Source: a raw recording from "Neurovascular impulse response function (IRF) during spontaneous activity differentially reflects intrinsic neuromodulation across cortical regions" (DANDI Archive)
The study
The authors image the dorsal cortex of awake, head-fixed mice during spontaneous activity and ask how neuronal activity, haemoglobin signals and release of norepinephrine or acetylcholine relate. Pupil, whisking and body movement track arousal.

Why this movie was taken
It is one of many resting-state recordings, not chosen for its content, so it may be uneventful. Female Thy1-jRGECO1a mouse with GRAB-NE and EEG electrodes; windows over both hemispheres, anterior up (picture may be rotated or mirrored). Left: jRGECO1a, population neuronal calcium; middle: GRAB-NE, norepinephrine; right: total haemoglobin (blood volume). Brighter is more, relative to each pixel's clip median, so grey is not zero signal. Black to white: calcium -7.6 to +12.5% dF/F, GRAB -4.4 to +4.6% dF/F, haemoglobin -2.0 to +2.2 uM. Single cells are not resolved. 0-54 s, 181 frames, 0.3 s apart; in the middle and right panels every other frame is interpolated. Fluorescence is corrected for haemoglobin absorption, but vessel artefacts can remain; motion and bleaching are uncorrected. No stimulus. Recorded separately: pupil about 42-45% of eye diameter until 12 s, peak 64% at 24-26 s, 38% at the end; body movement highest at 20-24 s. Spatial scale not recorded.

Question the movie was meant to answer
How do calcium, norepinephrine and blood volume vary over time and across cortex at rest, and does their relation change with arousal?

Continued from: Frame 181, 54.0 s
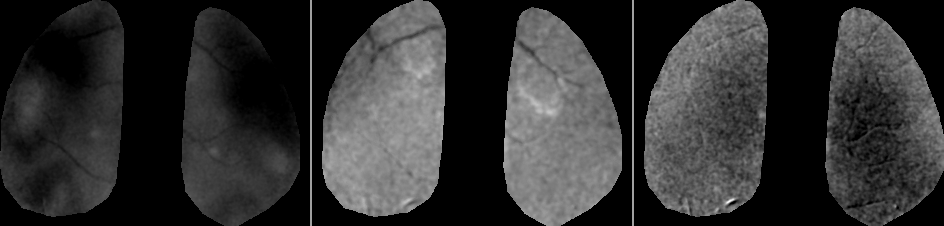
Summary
Cortical pyramidal neurons fire together, local activity dilates arterioles, and locus coeruleus axons release norepinephrine, which tracks arousal and can constrict arterioles. At low arousal, population calcium came in brief lateral bursts lasting under about a second, some one-sided (8.1-8.7, 35.4 s) and some bilateral (4.5, 6.0, 42.3, 52.8 s). Around 12-13 s, as body movement rose and the pupil began to dilate, medial cortex of both hemispheres fired for about four seconds, and arteries there filled by 14.4 s. Broad activity built again from 18.0 s, surged medially at 21.6-23.1 s during the separately recorded movement peak, and was still subsiding at 26.1 s. Branching surface vessels, probably pial arteries, dilated from about 22.2 s, and blood volume peaked near 24.0 s. Allowing for blood volume, GRAB-NE was raised from about 12 s and highest at 21-29 s, then fell as the pupil shrank; release plausibly helped constrict vessels after 24 s. The recording ended with an abrupt bilateral calcium drop at 53.7 s, probably a down state.

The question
Partly. Calcium varied regionally: lateral bursts at rest, broad central-medial activation around arousal. Blood volume mostly swung together across both hemispheres, as the global, pupil-related component does in other awake mice (PMC4922613). Local coupling was clearest at 14.4 and 22.2-24.0 s, with medial blood volume following calcium by about 0.6-1.2 s; at rest, local calcium predicted local blood volume only weakly. Fast GRAB-NE swings opposed blood volume without visible delay and reversed within 0.6 s, too quickly for norepinephrine, so absorption, motion and pulsations too fast for the 0.6 s sampling are likelier. The slower component followed the pupil (correlation about 0.9 after allowing for blood volume), as noradrenergic axons do elsewhere (PMC10238096), and release is well supported there. One arousal episode, with motion and bleaching uncorrected, cannot establish a general change in coupling.

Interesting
1. Fast GRAB-NE swings opposed blood volume by about 2.3% per uM here, about 1% in two other recordings of this mouse, but only 0.2% with a norepinephrine-insensitive sensor in another animal. Anteromedial rings followed their surroundings at about 1.4 times the amplitude although blood volume moved similarly, so they probably mark strong sensor expression. Simple absorption would not scale with expression, yet the speed argues against norepinephrine. High confidence in the measurements, low in the cause. Test with full-rate data, histology and the mutant sensor in the same preparation.

2. Close-up-side anterolateral cortex dropped well below central cortex after its strongest bursts (3.9-4.5, 8.7, 16.8 s), suggesting brief silent periods from inhibition or a local down state. Moderate confidence there; far-side lows were mostly no deeper than usual. Test with laminar recordings of spikes and interneurons, triggered on many bursts.

3. The side with larger dilation switched: medial blood volume rose more on the close-up side at 13-15 s but on the far side at 22-24 s, while calcium was slightly stronger on the close-up side both times. A fixed difference in arterial reserve cannot explain that; norepinephrine or arterial history might. Moderate confidence in the switch, low in the explanation. Test with two-photon arteriole diameters and repeated matched bilateral stimulation.

